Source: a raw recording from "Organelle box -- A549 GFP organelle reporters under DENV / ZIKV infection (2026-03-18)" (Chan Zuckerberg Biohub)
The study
Live A549 human lung adenocarcinoma cells, each well carrying one GFP-tagged organelle marker, were imaged in 3D every 6 h on a spinning-disk confocal, with dengue virus, with Zika virus or uninfected (two control wells).

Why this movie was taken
It is one of 9 fields from well C1, the dengue well for the MAP4 marker, in a collection made to follow organelles under infection; it was not chosen for what it shows. Left panel: GFP-tagged MAP4, marking microtubules, as a maximum projection that may not span the whole cell depth (gamma 0.7; the brightest parts can saturate). Right panel: label-free phase of the same field, one plane, reconstructed from brightfield. No channel reports which cells are infected. Four frames, at 0, 6, 12 and 18 h after the first; filming began a few hours after virus was added, dose not given. 0.353 µm per pixel. Cells can move, divide or detach unseen between frames. Bleaching, drift and focus are uncorrected. Fields of one well may overlap and are not independent replicates.

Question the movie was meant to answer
Do the MAP4-marked microtubules, and the shape and number of cells, change over 18 h in a dengue-exposed well, and does any change differ from uninfected or Zika wells?

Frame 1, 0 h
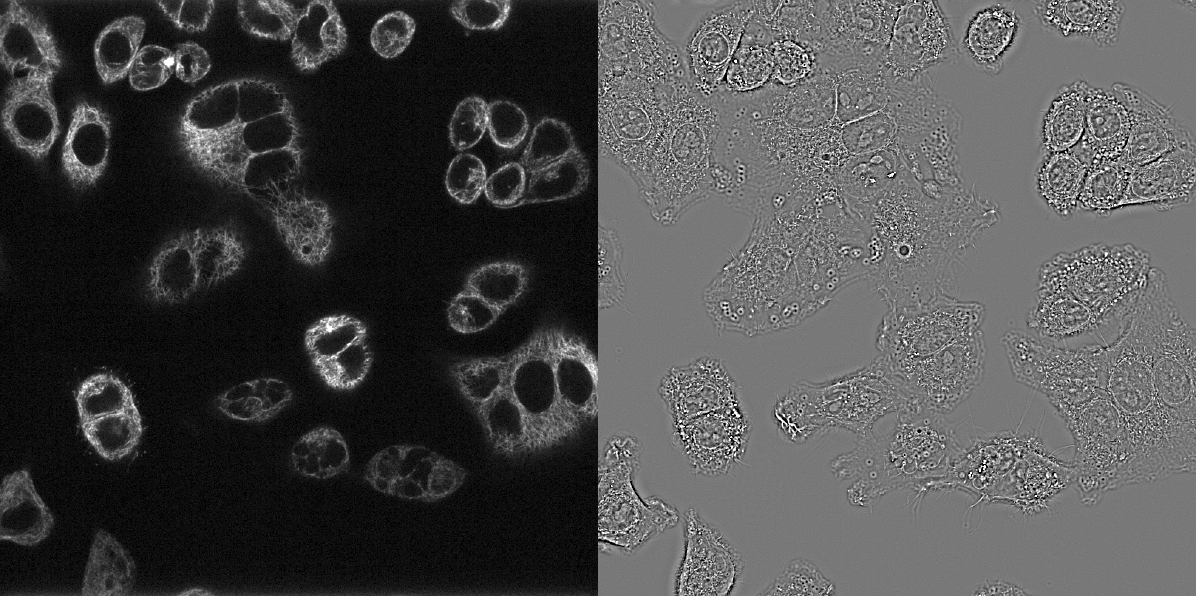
These A549 lung epithelial cells build a microtubule network that positions the nucleus, carries vesicles and organelles, and is rebuilt into a spindle at each division. MAP4 binds along the microtubule lattice and stabilises it, so GFP-MAP4 shows where polymer lies and leaves nuclei dark. In other work, flavivirus infection gathers microtubules into cages around remodelled ER beside the nucleus [PMC10766649], yet Zika replication carried on without polymerised microtubules once the virus had entered [PMC10754076], so how much dengue needs them is unsettled. The experiment asks whether the network, cell shape or cell number changes over 18 h.

At this point the cells are mostly in interphase and attached. MAP4 forms dense perinuclear meshes with fine filaments radiating outward, and no clear spindle is visible. Phase shows spread cells with thin lamellae alongside compact, thicker clusters. Cells cover about 62% of the field but the MAP4 signal only about 23%, probably partly because the projection misses microtubules near the substrate. One large patch holds four dark nuclei divided by thin MAP4-lined partitions. Phase shows separate nuclei with their own nucleoli and straight bright borders between some of them, so tightly packed neighbours are more likely than one lobed nucleus, though a multinucleate cell is possible. Three compact lower cells are different: MAP4 strands divide each nuclear region into several unequal compartments, as folded, lobed or multiple nuclei would. A bright MAP4 focus between two small neighbouring cells may be a midbody left by recent division. Such variety is common in A549 cultures, and with virus already present for hours, this frame is neither an uninfected baseline nor proof of infection.

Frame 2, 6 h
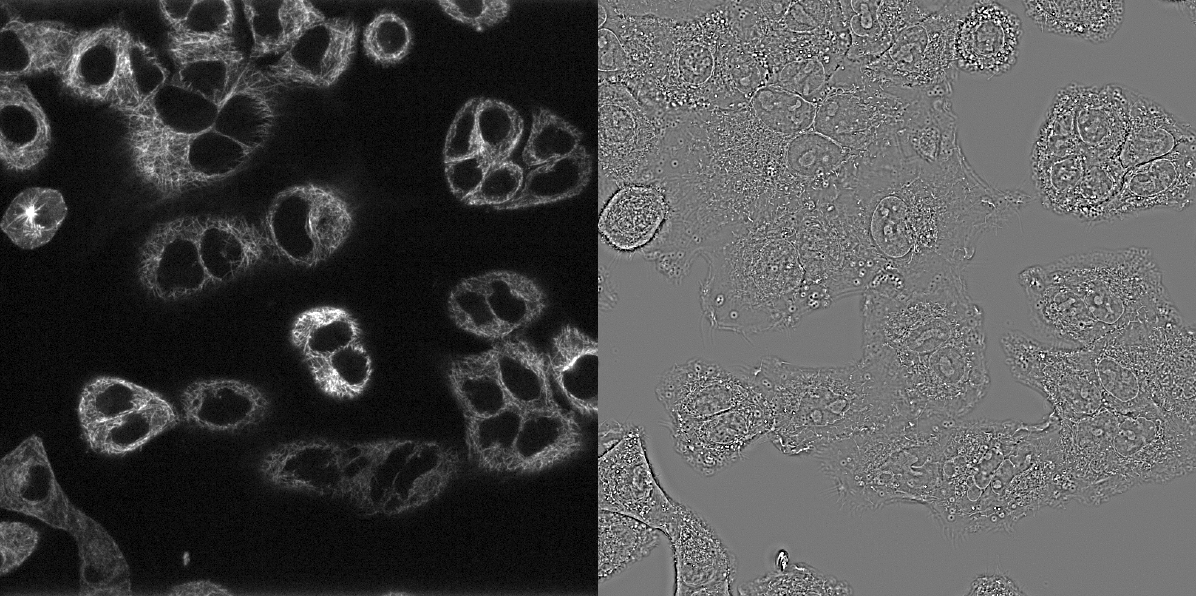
The cells kept spreading and joining their neighbours. Cell-covered area rose from about 62% to 71% of the field as sheets replaced several gaps between the lower cells and the compact, subdivided cells there flattened. The tight cluster of rounded cells has scarcely widened, but its MAP4 meshes now lie side by side. These microtubule networks enlarge without obvious collapse, as expected of healthy epithelial cells settling or growing.

One cell is newly rounded, with a bright MAP4 aster, a second smaller focus and a hazier cytoplasm. It is probably in early mitosis: phosphorylated MAP4 lets go of microtubules [PMC6743305], and mitotic kinases are thought to do this as the spindle forms. The spindle may be tilted or abnormal. The midbody-like focus is gone.

In the four-nucleus patch, three nuclei stay packed along straight borders and the fourth is no longer in its old place, as rearranging neighbours would do more easily than one multinucleate cell. Among the lower cells, one whose nucleus looked subdivided now shows a single notched nucleus, so some of those compartments were probably folds, while the two lowest have joined their meshes and keep several unequal compartments.

Beneath the packed group, a cell has a kidney-shaped nucleus indented by dense microtubules. Flavivirus replication compartments can bend a nucleus this way, but in glioma cells mature ones took about 48 h with dengue [PMC8699624], and an ordinary centrosomal array can do it too.

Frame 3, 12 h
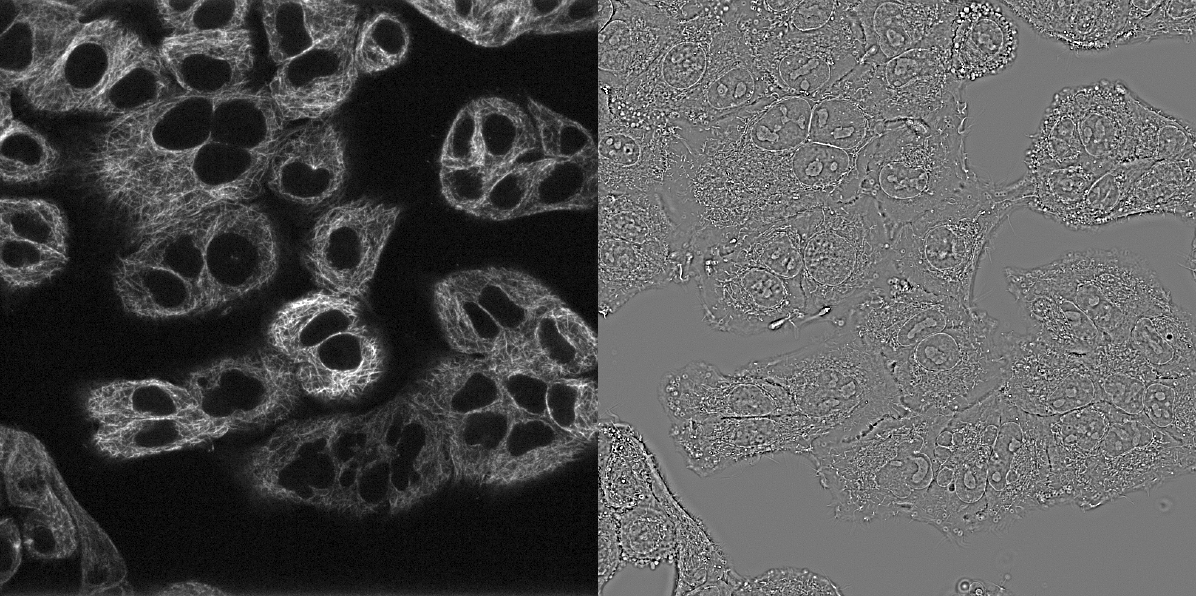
The culture is still proliferating and knitting together. The cell with the bright aster has probably completed mitosis: two small cells with complete interphase meshes now sit side by side in its place, which argues against an arrested spindle. The former two-nucleus pair now has three nuclei, and two cells occupy the area of the kidney-nucleus cell, so further divisions or migration probably happened unseen. One of the three nuclei is round, unusually large at about 260 µm² (a typical nucleus here is nearer 140), lacks clear nucleoli and has a pair of tiny MAP4 dots over its centre. These are probably duplicated centrosomes, so this cell may be close to entering mitosis.

One of the two cells in the kidney-nucleus area gathers microtubules at a bright MAP4 focus inside a nuclear notch about 2 µm deep. This looks like a centrosome pressing on the nucleus, and it strengthens the ordinary explanation for the earlier indentation without excluding infection.

MAP4 filaments now reach farther into the lamellae and neighbouring meshes meet. Spreading explains only a small part of this: cell-covered area grew from about 71% to 77%, while the MAP4 footprint jumped from about 31% to 51%. An uninfected field made a similar jump over the same 6 h, so the projection probably now catches more microtubules near the substrate, and the change cannot be credited to dengue. The lowest cell or cell pair still contains many unequal nuclear compartments, subdivided since the first frame, perhaps from a past failed division. Its filaments persist, so it is not visibly dying. Nothing here resembles general virus-driven microtubule collapse.

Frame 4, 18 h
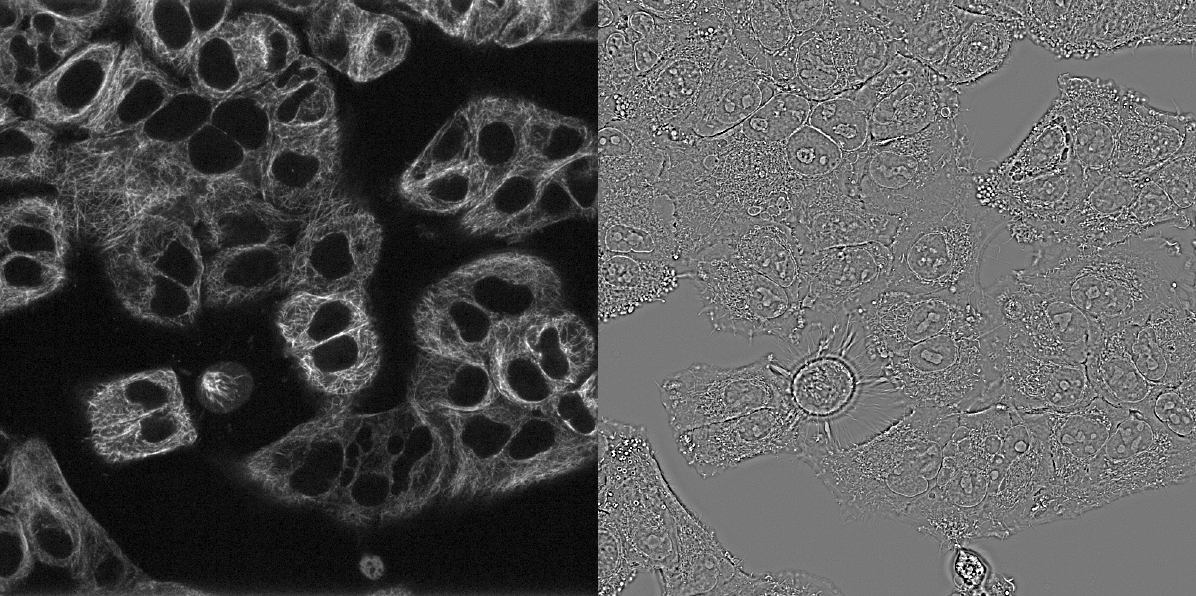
The culture is still cycling, with microtubules intact 18 h into filming and cells now covering about 84% of the field. The cell beside the small pair at the lower left, in interphase at 12 h, has entered mitosis: it has rounded up, leaving retraction fibres anchored to the substrate, and its interphase mesh has given way to a MAP4-rich half-spindle in hazy cytoplasm. Only one pole is clear, probably because the spindle is tilted, though a monopolar spindle cannot be excluded. Similar rounded cells with one visible fan appear in uninfected wells.

Above it, two smaller nuclei with separate meshes replace the cell with the large round nucleus. This fits the division that its size and paired centrosome-like dots suggested.

In the cell with the nuclear notch, the indentation has become shallower, from about 2 µm to under 1 µm, and a faint focus now lies over the nucleus. A mobile centrosome would explain this better than a fixed viral compartment. Above that cell, however, another nucleus is now a crescent wrapped around a round ball of MAP4 mesh. A flavivirus compartment could look like this, but an uninfected cell also curves its nucleus around a MAP4-rich region, so the shape alone does not mark infection.

A small phase-dense body with compact, diffuse MAP4 near the lower sheet edge is probably a dying cell or fragment, but the lowest many-compartment cells keep their filaments. Uninfected fields also divided and filled in over these 18 h, so growth in this field is not itself a sign of dengue, and without infection labels an effect on some cells cannot be ruled out.

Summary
A549 cells use microtubules to position nuclei and organelles in interphase, and rebuild them into a spindle to divide. MAP4 binds and stabilises these polymers. At 0 h, mostly interphase cells held dense perinuclear meshes, some in compact, thick clusters. By 6 h the lower compact cells had flattened and neighbours were joining, while one rounded cell carried a bright MAP4 aster, probably early mitosis. By 12 h two interphase cells occupied its place, so division probably finished, and another cell had a large nucleus with paired centrosome-like dots; two smaller nuclei replaced it by 18 h. The MAP4 footprint jumped between 6 and 12 h far more than the cells spread, so a shift in the imaged depth probably contributed most. By 18 h another cell had rounded on retraction fibres, exchanging its interphase mesh for a half-spindle. Cells remained mostly attached with intact networks while their cover of the field rose from about 62% to 84%. A compact, phase-dense body at 18 h is probably a dying cell or fragment. Overall, this population kept growing and spreading, without visible microtubule collapse or widespread death.

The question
Partly. Within this field, cells spread steadily and nuclei become more numerous, with mitotic cells at 6 and 18 h and probable daughters at 12 and 18 h. Migration across the field edges and uncertain nuclear counts prevent a firm growth rate. The MAP4 footprint rises from about 23% to 56% of the field, but its sharpest jump (6 to 12 h, relative to cell-covered area) recurs in an uninfected field, so it is not evidence of dengue. Two uninfected fields, one from each control well, also divided and gained cover (about 42% to 57%, and 41% to 58%), and two further dengue fields kept intact meshes. One Zika field gained little cover (about 47% to 50%) and had several compact or detaching bodies by 18 h, but one field cannot establish a Zika effect. No dengue-specific change is apparent in these few fields, whose starting densities differ. Infected cells are unmarked, dose is unknown and filming began after virus addition, so low infection, an early stage, or little effect on MAP4 would all fit. In other cells, mature dengue compartments took about 48 h [PMC8699624]. A firm comparison needs all fields, later times and an infection marker.

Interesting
1. One lower cell or tight cell group keeps many unequal nuclear compartments from 0 to 18 h, with intact filaments. It could be multinucleate after failed division or fusion; moderate confidence. A neighbour that looked similarly subdivided at 0 h had a single notched nucleus by 6 h, so folding can mimic this. Membrane and DNA labels with minute-scale imaging, in infected and control wells, would test it.

2. Nuclear notches lie beside dense MAP4 at 6 and 12 h; one becomes shallower by 18 h, when a different nucleus forms a crescent around a MAP4 ball. A similar nucleus in an uninfected field shows that this needs no virus. A mobile centrosome pressing on the nucleus is plausible, though a viral compartment is not excluded; low to moderate confidence. Label centrosomes, lamin and dengue NS3 or double-stranded RNA, then briefly depolymerise microtubules.

3. The central pair and lower-left pair stay together for 18 h, their nuclei flanking a shared border. Their microtubule layouts differ: in the central pair much of the mesh lies on the far side of each nucleus, while by 12 h about two thirds of the lower-left pair's MAP4 extends to one side, with bundles along the border. They may be sisters; persistence is fairly clear, kinship uncertain. Lineage tracking with junction and centrosome markers would test this, and low-expression MAP4 or tubulin labelling would check for reporter-induced stabilisation.

